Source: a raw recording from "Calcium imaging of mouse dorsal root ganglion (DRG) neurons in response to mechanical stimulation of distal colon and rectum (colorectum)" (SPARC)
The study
The collection was made to characterise how sensory neurons serving the mouse distal colon and rectum respond to chemical stimuli, and where they lie in thoracolumbar and lumbosacral dorsal root ganglia (DRG). Mechanical stimuli, distension and mucosal shear, were given before the chemicals.

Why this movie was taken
It is one mechanical-stimulus recording of many, not chosen for its content. It shows a live ex vivo T13 DRG, still connected to the colorectum, from a 17.5-week female mouse in the zymosan group. VGLUT2 sensory neurons express GCaMP6f (brighter when calcium rises); only a small share of a ganglion's neurons serve the colon. The stimulus, inferred from the file name, is probably graded distension (15 to 60 mmHg); onset times are not recorded. Top: widefield fluorescence, reduced in size. Bottom: same field, aligned, each spot's rise over baseline relative to its surroundings (black none, white 4%), lightly smoothed in space and time. It hides field-wide changes; focus shifts, movement or debris can light it up, and rings or crescents during shifts are probably dust. 175 frames, 0 to 34.8 s, about 0.2 s apart, one kept in 12, so brief events can be missed. Scale unknown.

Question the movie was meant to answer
Do any neurons in this ganglion change their calcium signal during the recording, and if so, where and when?

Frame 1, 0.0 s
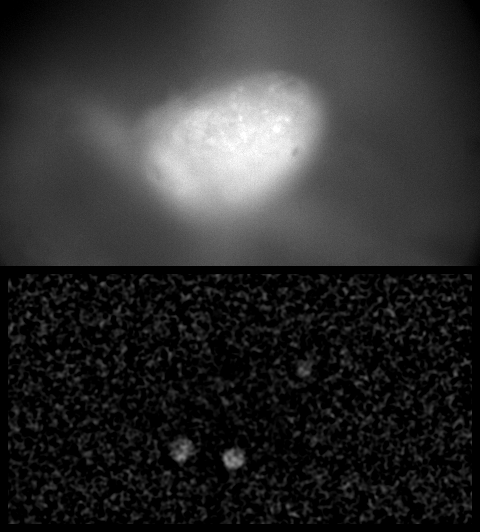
This is a T13 dorsal root ganglion, a compact capsule of sensory cell bodies with a nerve or root leaving one end, still wired to the colorectum. Each neuron sends one branch to the periphery and another toward the spinal cord. In colonic afferents generally, stretch of the gut wall opens mechanosensitive channels in the endings, spikes travel inward and invade the soma, and voltage-gated calcium channels admit calcium that GCaMP6f reports. Calcium clears more slowly than spikes end, so each signal outlasts its burst. The experiment asks which of these VGLUT2 neurons respond to a gut stimulus, probably graded distension; zymosan, an inflammatory agent, may have altered their excitability.

Most of the ganglion glows steadily from resting GCaMP6f and out-of-focus cells, with individual somata resolved mainly along one side. Three discrete, soma-like spots already stand above baseline: two near the ganglion's blurred lower margin and a weaker, smaller one among the resolved cells toward the end opposite the nerve. Their compact, separate shapes fit individual neurons rather than a tissue shift. They may be firing spontaneously, or still clearing calcium from earlier activity; with onset unknown, an early stimulus response is also possible. One frame cannot tell whether they are rising or falling.

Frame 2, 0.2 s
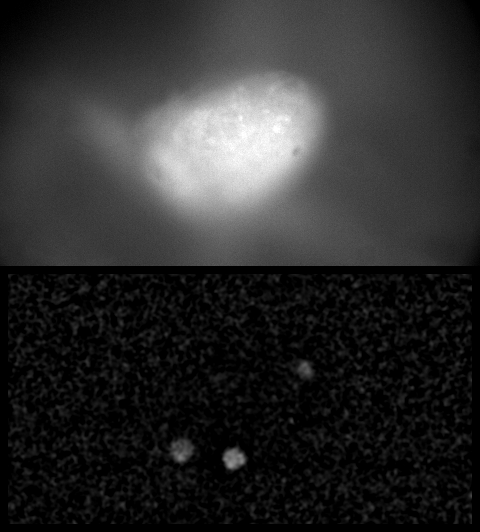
The same three neurons hold their calcium above baseline, and no new cell joins them. Each spot keeps its place and compact outline, which supports reading them as individual somata rather than chance speckle. The two near the lower margin remain the stronger pair. The small one toward the end opposite the nerve stands out slightly better, but mostly because the background speckle has dropped, so I would not call it a rise.

A steady level over 0.2 s says little about firing. In sensory somata generally, GCaMP6f signals fade over several hundred milliseconds or longer, because calcium must be pumped out or buffered and must then unbind from the sensor, and smoothing in time further blends neighbouring frames. Continued spiking and slow clearance after an earlier burst therefore both remain possible. The resolved cells look marginally softer, perhaps from a small focus change, but the spots show no paired bright and dark edges that would suggest movement.

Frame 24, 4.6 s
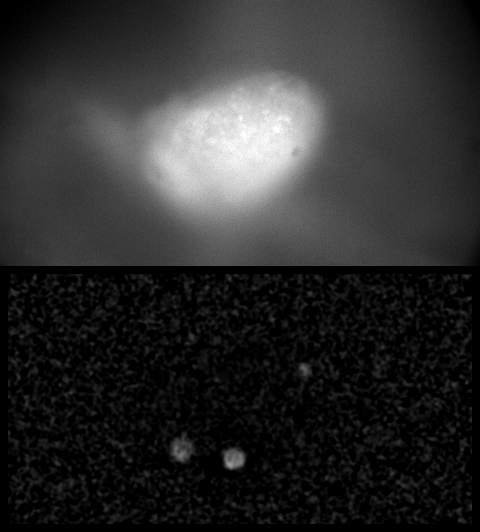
The same three neurons keep their calcium above baseline for another 4.4 s. The pair near the lower margin changes little, and the one farther from the nerve stays the strongest, about 2% brighter than its own middle level over the recording. The small one at the end opposite the nerve weakens slowly, which fits a gradual loss of calcium, though slow bleaching could mimic it.

So long a plateau weakens the idea of a burst just before recording. In similar colorectal preparations, GCaMP6f in DRG somata returns to baseline within 1 to 2 s of an action potential [PMC6513768]. If the lower pair are neurons, they are therefore probably still firing, or holding a raised resting calcium, rather than clearing an old load.

One other source joins briefly. A compact spot near the ganglion's edge on the resolved side, toward the nerve, lights at about 2.2 to 2.8 s and is gone by 3.2 s, as a single small calcium transient would be. It is weak, but it exceeds the speckle. No shared rise marks a distension response. No matching somata can be seen in the blurred region where the lower pair lies, so their identity stays open.

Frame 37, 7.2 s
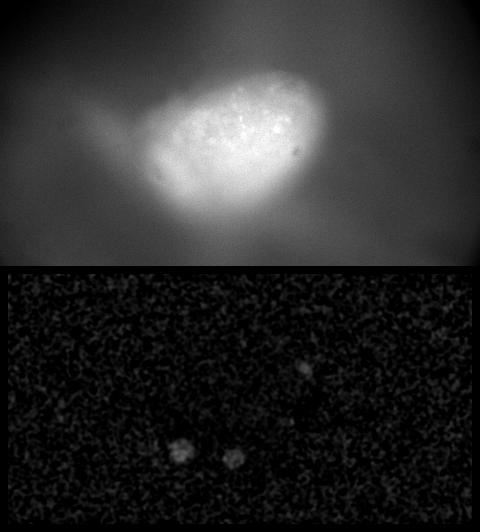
The lower-margin cell farther from the nerve is losing its calcium signal while its neighbour holds steady. It stays near its earlier level until about 5.4 s, then fades over the next 2 s to roughly half, so the cell nearer the nerve is now the stronger. Divergence between adjacent spots makes shared bleaching or a general focus change a poor explanation, and favours two independently active neurons, although neither soma can be resolved.

GCaMP6f usually releases calcium faster than this, so the decline probably follows slow extrusion and mitochondrial release after firing stopped, or a gradual fall in firing rate. The neighbour's plateau would fit continued low-rate spiking.

The small cell opposite the nerve remains weakly raised. Its slightly stretched outline should not be read as a response: faint paired bright and dark patches beside the nearby dark fleck suggest a slight tissue shift at 7.2 s, after the fading had begun. No new neuron has joined.

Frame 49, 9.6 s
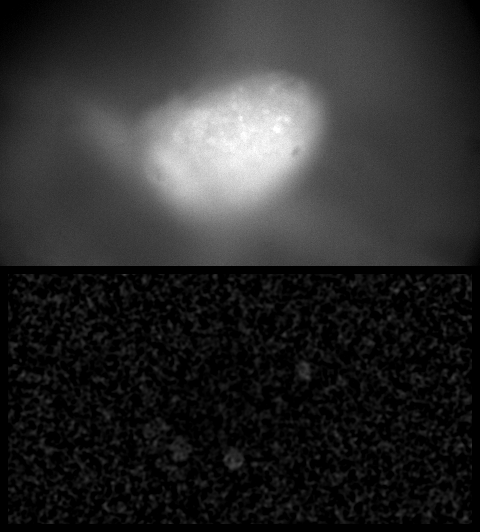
The lower-margin cell nearer the nerve now loses its calcium signal in turn. It begins to slip from about 7.2 s, falls most between 7.6 and 8.2 s, pauses, and by 9.6 s is at roughly half of its earlier level and close to the speckle. The cell farther from the nerve stops fading, recovers slightly to about 8.6 s, then sags again by 9.6 s, though it remains the stronger of the two. Staggered declines in place are hard to get from fixed particles or shared bleaching, which strengthens the case for two neurons, each probably slowing its firing at its own time. Receptor adaptation or a falling stimulus could cause this, but without a stimulus time neither can be tested.

The farther cell's small recovery suggests low-rate spiking rather than a calcium tail alone. The small cell opposite the nerve stays weakly raised and keeps drifting down.

A faint point among the resolved somata near mid-ganglion shows at about 8.0 to 8.2 s and again at 9.6 s. It barely exceeds noise, so I would only flag it. A faint patch beside the fading cell, toward the nerve, around 9.2 to 9.6 s is no stronger, and it lies close to a dark mark that a slight shift could light up.

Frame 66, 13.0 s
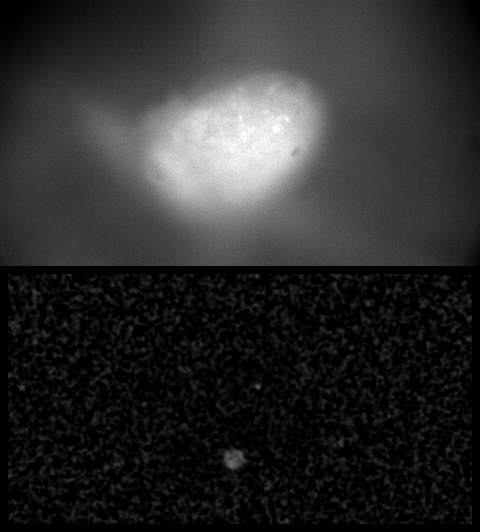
The lower-margin neuron farther from the nerve loads calcium again, the clearest rise so far. Its signal sinks to a faint ring at 10.2 s, is back above its 9.6 s level by 10.8 s, and stays there to 13.0 s. A rise within about 0.6 s and then a plateau fits a new bout of spikes opening voltage-gated calcium channels. Since DRG somata in similar preparations return to baseline within 1 to 2 s [PMC6513768], continued firing probably holds the level. This makes a live cell more likely than a particle.

The neighbour nearer the nerve sinks toward the speckle, rebounds briefly at 11.6 to 11.8 s and is lost by 12.6 s, so the two are not driven together.

A second neuron, among the resolved somata near mid-ganglion, is firing in brief repeated events. Its compact spot peaks at 9.8 s, 11.4 s and again around 13.0 s, falling close to the speckle between, always in the same place and about as wide as the in-focus somata. An event every 1.6 to 1.8 s, each lasting under a second, fits single spikes or short bursts, while a bright soma beside it stays level, which argues against focus. Distension or spontaneous discharge could drive either cell. The suspected fourth neuron does not persist, so it was probably noise. The small cell opposite the nerve continues its slow decline.

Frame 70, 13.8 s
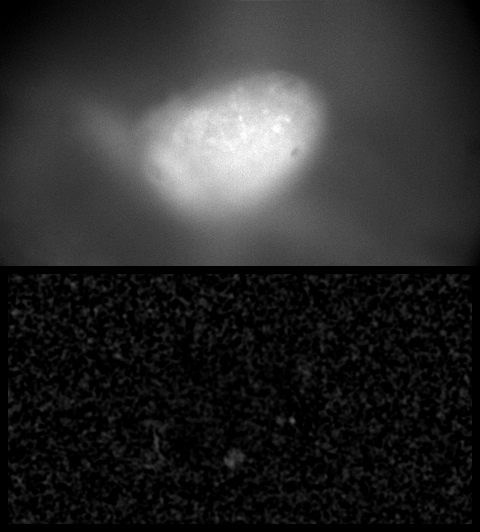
The lower-margin neuron farther from the nerve begins to lose its calcium signal. It holds to about 13.2 s, then drops by roughly a third by 13.8 s and becomes patchy. The somata and the dark fleck keep their places to within a small fraction of a cell's width up to about 13.6 s, so this fade starts while the tissue is still, and calcium clearance after firing slows is the simplest reading. A small focus change remains possible.

The mid-ganglion neuron completes another brief event, brightest at about 13.2 s and much weaker by 13.8 s. A rise and fall within about a second fits a short spike burst followed by clearance. The neighbour of the lower-margin neuron stays silent.

From about 13.4 s a faint haze appears beside the dark mark at the nerve end and by 13.8 s has sharpened into a thin, curved line, while two small spots light beside the dark fleck at the opposite end. A line and paired spots at existing marks are not soma-shaped. The unsmoothed image shows little movement yet, so they probably spread in from neighbouring frames through the panel's smoothing in time, and I would not read them as calcium entry.

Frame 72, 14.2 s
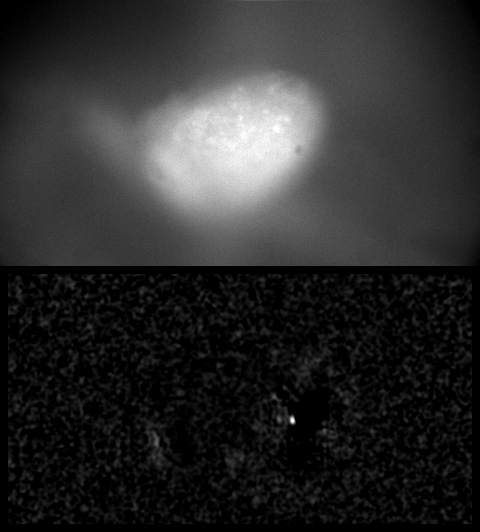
The brightest spot so far is not a neuron loading calcium. It sits where the dark fleck lay at 13.8 s, and by 14.0 s the fleck has moved away from the nerve, uncovering the glowing tissue beneath, while the dark halo marks where it now blocks light. The resolved somata barely shift against each other or the ganglion's outline, so the fleck is probably debris or dust in another plane, not part of a cell. The mark at the nerve end also pairs a bright nerve-side edge with a dark far side, which fits a common displacement between tissue and marks. A colon movement tugging the nerve could cause it, but so could bath flow or drift.

The lower-margin neuron farther from the nerve keeps losing signal and is only a faint, diffuse patch by 14.2 s. Calcium clearance after firing slows would fit, but a focus change during the displacement could too. Its neighbour stays silent, and no new neuron convincingly responds.

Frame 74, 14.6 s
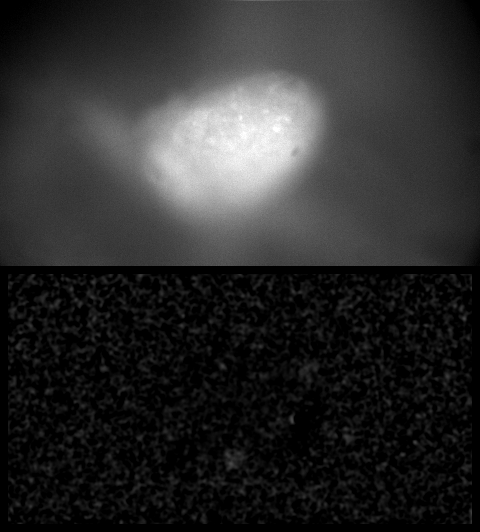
The displacement reverses completely: the curved line at the nerve end is gone by 14.4 s, and the dark fleck slides back toward the nerve, returning to its place by 14.6 s apart from a thin crescent that smoothing in time would leave. The whole excursion lasts only about half a second, starting abruptly at 14.0 s. So short a shift argues against steady stage drift. A brief tug through the nerve or a bath ripple fits better, but neither identifies a distension step.

The lower-margin neuron farther from the nerve hardly changes while the fleck moves out and back. Its patch looks a little rounder by 14.6 s, but its strength is the same within noise as at 14.2 s, so I see no new calcium entry. Because its fade began before the shift and is not undone when the shift relaxes, movement explains little of it; slower firing and calcium clearance remain the better account. Its neighbour stays silent.

A faint, broad patch among the resolved cells opposite the nerve is the small cell there, still drifting slowly down. A faint point near the resolved-side edge toward the nerve, at the site that flashed near 2.4 s, also rises just above the speckle at 14.6 s.

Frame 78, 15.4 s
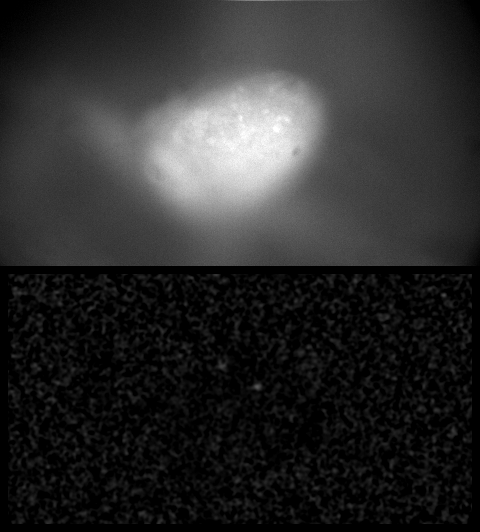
The mid-ganglion neuron fires again. Its compact spot is faint at 14.8 s, plain at 15.0 s, strongest by 15.2 s and still raised at 15.4 s, in the same place as its earlier events near 9.8, 11.4 and 13.2 s. A rise within a few tenths of a second fits a short spike burst opening voltage-gated calcium channels, and the spacing of about 2 s continues its nearly regular pattern. I see no dark partner edge, and the fleck is already back in place, so movement is a weak explanation. Regular discharge of this kind could be intrinsic to the soma or its axon, or arrive from the endings; the movie cannot say which.

A second, fainter point near the resolved-side edge toward the nerve, hinted at from 14.4 s, stands out by 15.4 s. It lies where a spot flashed near 2.4 s, so the same small neuron may be active again.

The lower-margin neuron farther from the nerve persists to 14.8 s, then falls into the speckle by 15.2 s, completing a decline that began at about 13.2 s. Calcium clearance would fit. Sources changing in opposite directions give no sign of a ganglion-wide distension response.

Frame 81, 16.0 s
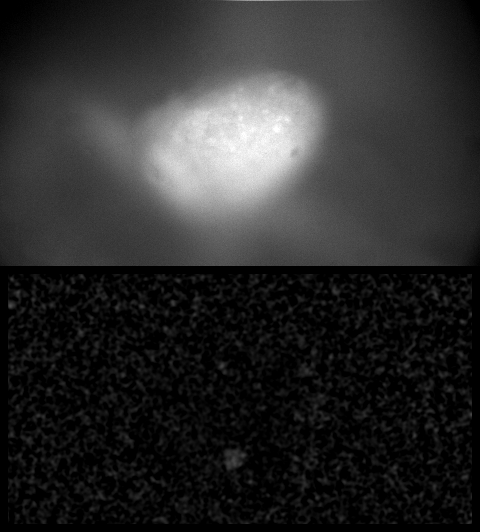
The lower-margin neuron farther from the nerve is loading calcium again, one of the clearest rises so far. Its place is at background at 15.4 s, shows at most a trace at 15.6 s, stands out by 15.8 s and strengthens by 16.0 s. The patch is centred where the earlier signal lay, to within a small fraction of its width, so this is the same source firing in a third bout after the opening plateau and the rise at 10.8 s. Filling in within about 0.4 s, with no dark partner edge, fits a spike burst opening voltage-gated calcium channels. Its even, broad disc, several times wider than the in-focus somata, probably comes from a soma well out of the focal plane. Distension or spontaneous firing could drive it.

The mid-ganglion neuron fades from 15.6 s and is close to the speckle by 16.0 s. That brief course fits calcium clearing after a short burst, as in its earlier events.

The fainter point near the resolved-side edge stays weakly raised, and no ganglion-wide response is evident.

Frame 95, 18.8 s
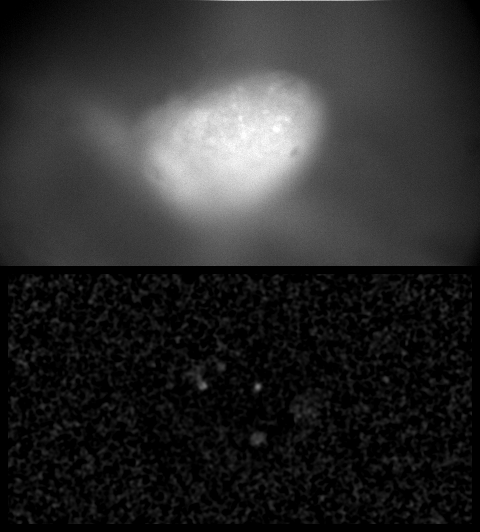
Several neurons load calcium one after another, the busiest stretch so far. The lower-margin neuron nearer the nerve returns by 16.4 s, at its original place, and fades through 17.4 to 17.8 s. Its neighbour peaks at about 17.0 s, dips, holds until 18.0 s and is nearly gone by 18.8 s. For once the original pair overlaps, though the two neither rise nor fall together.

The mid-ganglion neuron fires faster and more strongly. Events at 17.0, 17.8 and 18.4 s follow before the previous load has cleared, so its calcium climbs in steps, as expected when spikes summate. Another lower cell, set deeper into the ganglion, emerges at 18.6 to 18.8 s.

On the nerve side, one spot is active at 17.2 to 17.8 s, and a second lights from 18.6 s about one cell's width deeper into the ganglion. The tissue is steady then, so these are probably two neighbouring neurons rather than one displaced by movement. The point near the resolved-side edge flickers weakly.

Such staggered timing argues against a common focus change. Afferents with different distension thresholds could produce it, but so could independent spontaneous bursts. The fleck itself shifts slightly toward the nerve over this interval, so the diffuse patch beside it is probably optical.

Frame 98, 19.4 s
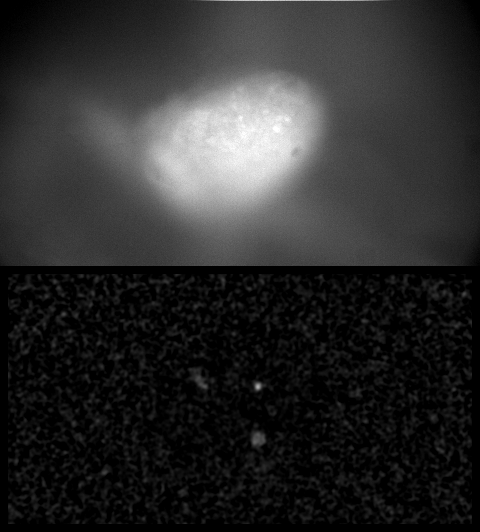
The lower cell set deeper into the ganglion keeps its calcium raised, now as a fuller patch. It strengthens by about 19.0 s and then levels off through 19.4 s in the same place, which fits a spike burst opening voltage-gated calcium channels, followed by continued firing or slow clearance. Its broad, even outline probably reflects a soma out of the focal plane.

The mid-ganglion neuron dims at 19.0 to 19.2 s, then brightens again by 19.4 s. New spikes adding calcium before the earlier load had cleared would explain this, and it continues the run of events seen since about 10 s. The deeper cell does not dip alongside, so focus is a weak explanation.

The nerve-side pair separates. The compact spot deeper in the ganglion holds to 19.0 s and then loses about a third of its signal, while its neighbour nearer the edge stays raised, leaving an elongated smear across both. Two adjacent somata, one clearing calcium as the other keeps firing, would look like this. The diffuse patch beside the dark fleck fades by 19.2 s as the fleck returns to its place. No other neuron convincingly joins.

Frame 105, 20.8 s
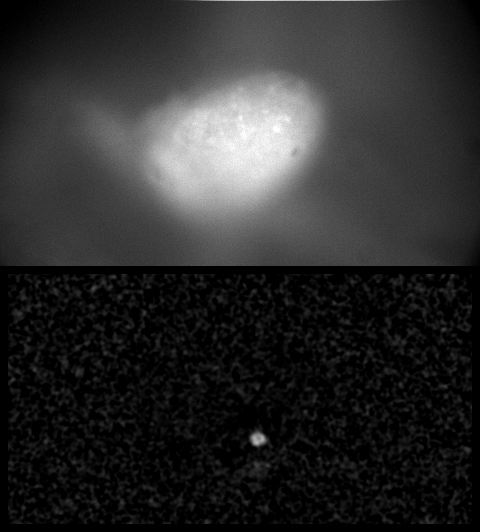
The neuron set deeper into the ganglion loads much more calcium, now the strongest soma-like signal of the recording, nearly 4% above its resting level. It sags slightly until 19.8 s, begins to climb at 20.0 s, peaks at 20.4 s and is still high at 20.8 s. A second rise on an unfinished first one fits renewed or faster spiking that admits calcium before the earlier load is cleared. Its disc is evenly bright across the centre once neighbouring frames are averaged, so the slight central dip at 20.8 s is within noise and says nothing about the nucleus. It is wider than the in-focus somata but narrower than the lower-margin pair, which probably places the cell moderately out of focus.

The mid-ganglion neuron fires once more at 19.6 s, its strongest event, then clears by about 20.4 s. The deeper of the two nerve-side spots brightens with it at 19.8 s and is gone by 20.6 s, while its neighbour near the edge fades more slowly. Calcium clearance after firing would explain these declines; the resolved somata do not blur and stay in place. A faint haze toward the lower margin is too diffuse to assign to a neuron.

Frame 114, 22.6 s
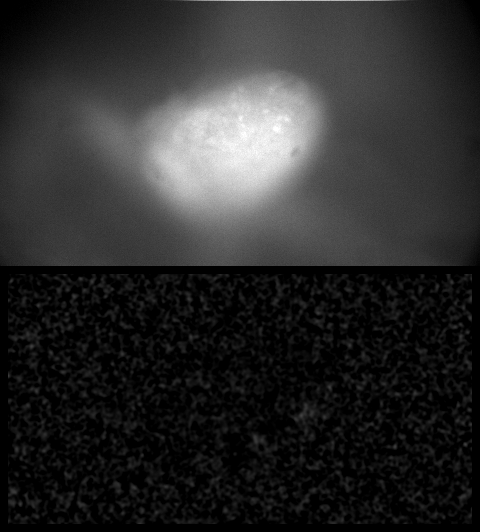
The neuron set deeper into the ganglion has probably stopped firing or slowed sharply, and is now clearing its calcium. Its signal falls from its 20.8 s level to roughly half by about 21.8 s and is close to the speckle at 22.6 s, without moving. That smooth decline over about 2 s fits calcium extrusion, buffering and release from GCaMP6f, and resembles the 1 to 2 s return reported for DRG somata after action potentials [PMC6513768]. The whole rise and fall in one disc makes this the best-supported single transient so far and a fixed particle unlikely.

The mid-ganglion neuron fires again. Its compact spot returns by 21.0 s at exactly its earlier site, peaks at 21.4 s, then fades and is lost by 22.4 s. It comes 1.8 s after its 19.6 s event, so the nearly regular discharge continues even as the deeper neuron declines, and the two show no shared drive.

The haze near the lower margin thins out. The point near the resolved-side edge flickers weakly at about 22.0 s. A diffuse patch beside the dark fleck at 22.6 s is more likely slight movement than firing.

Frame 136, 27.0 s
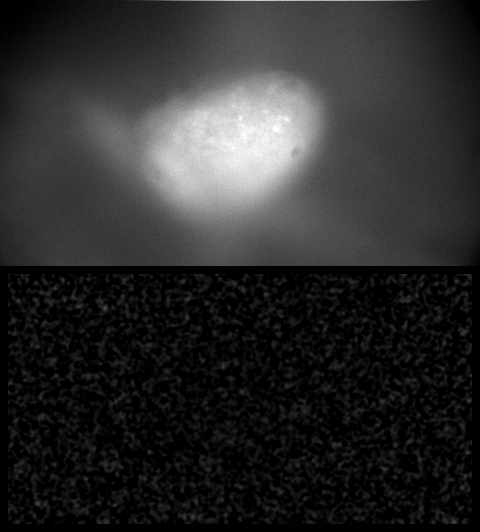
The ganglion falls almost silent, with most of its active neurons apparently back near their lowest calcium. The neuron set deeper into the ganglion finishes clearing by about 23.4 s and does not reload. The mid-ganglion neuron, which had fired about every 2 s, manages at most a trace at 23.0 s and then stops. The lower-margin pair stays dark. A stimulus ending, adaptation of the endings or a pause in spontaneous firing would each produce this quiet. Low-rate spiking below detection could still be missed.

One small neuron is probably still active. The point near the resolved-side edge flickers at 23.6, 24.4 and 25.2 to 26.0 s, and over this interval it averages higher than any quiet place I compared within the ganglion. Weak, irregular spiking would explain it.

The patch beside the dark fleck does not need a neuron. It is gone by 23.4 s, returns as a rounder patch at 24.8 s, shrinks by 25.6 s and is lost by about 26.2 s. The resolved somata sit slightly off their usual place from about 23.8 to 25.2 s, and the patch lies where a small movement of the fleck would light the tissue, so I would leave it as probably optical.

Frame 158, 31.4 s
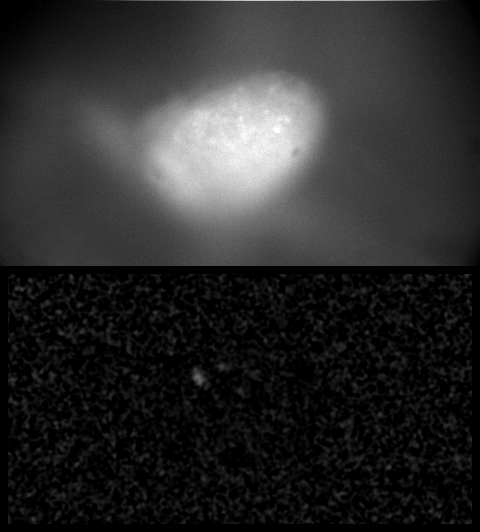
The quiet ends as neurons on the resolved side of the ganglion load calcium in sequence. The mid-ganglion neuron goes first, with a single event at 27.6 to 28.0 s at its old site, an isolated return after several silent seconds.

The small neuron near the resolved-side edge then shows its strongest activity so far. It climbs from 28.2 s to a peak at 28.8 s, falls to about half by 29.4 s, peaks again at 30.2 s and drops by 31.0 s, with a weak flicker at 31.4 s. Two rises about 1.4 s apart in one fixed place fit two bouts of spikes opening voltage-gated calcium channels, the second beginning before the first had cleared.

As it fades, a larger signal appears closer to the nerve, first visible at 30.8 s and plain by 31.4 s. It lies where the nerve-side spot nearer the edge was active at 17.4 s, so the same neuron is probably firing again. The somata shift very slightly at about 30.4 s and then stay put, while this signal keeps growing, so movement is a weak explanation.

Distension recruiting afferents at different thresholds could stagger them this way, but so could spontaneous bursting. The lower-margin pair and the earlier deep neuron stay silent apart from a faint, uncertain rise of the pair's nerve-side member near 28 to 29 s.

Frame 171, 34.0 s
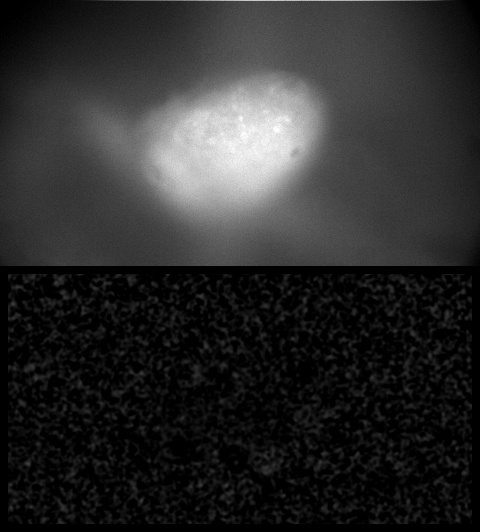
The neuron that was loading calcium closer to the nerve completes its main transient, and the resolved somata return almost to rest. Its signal concentrates into a compact spot by 31.8 s, weakens at 32.2 s and leaves a low, lasting tail from about 32.8 s. That fits a spike burst, after which calcium is extruded and leaves GCaMP6f, with perhaps some low-rate firing to hold the tail. The deeper part brightens while the part nearer the ganglion's edge dims, which slightly favours two touching cells over one soma.

The small neuron near the resolved-side edge is quiet at 31.8 to 32.4 s and then flickers weakly around 32.8 and 33.8 s, so continued low-rate firing is possible but not shown.

Toward the lower margin, a broad haze appears by about 32.4 s and holds steady to 34.0 s. It is roughly as wide as the discs of the original lower-margin pair, rises over less than a second, and comes without any shift of the resolved somata. A deep, defocused neuron starting to fire is therefore a fair reading, though at under 1% it is weak. The dark patch beside it is where the lower-margin neuron farther from the nerve lay, now dimmer than earlier in the recording, so it need not mean movement. No shared distension response is evident.

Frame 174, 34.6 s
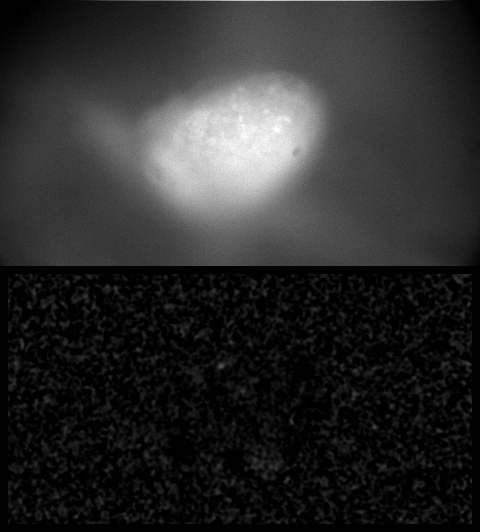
The small neuron near the ganglion's edge on the resolved side flickers once more as the recording nears its end. Its spot is faint at 34.2 s and clearer at 34.4 to 34.6 s, without a dark partner edge, at the site that fired at 28 to 30 s. It is about as wide as it was then and close to the in-focus somata, so its size is no argument against a cell. A low-rate discharge is a fair reading, but the signal is under half its earlier peak and only modestly above noise. A thin crescent lights the nerve-side edge of the dark fleck, which reports the fleck moving very slightly away from the nerve, so a small optical contribution remains possible.

The haze near the lower margin persists at the same strength, as a steady calcium rise in a deep, defocused neuron would, though a local focus effect is not excluded. The other active neurons stay near their lowest levels, apart from a weak tail in the nerve-side cell. The best evidence for firing remains the staggered transients in individual cells, with no shared response that could be tied to distension.

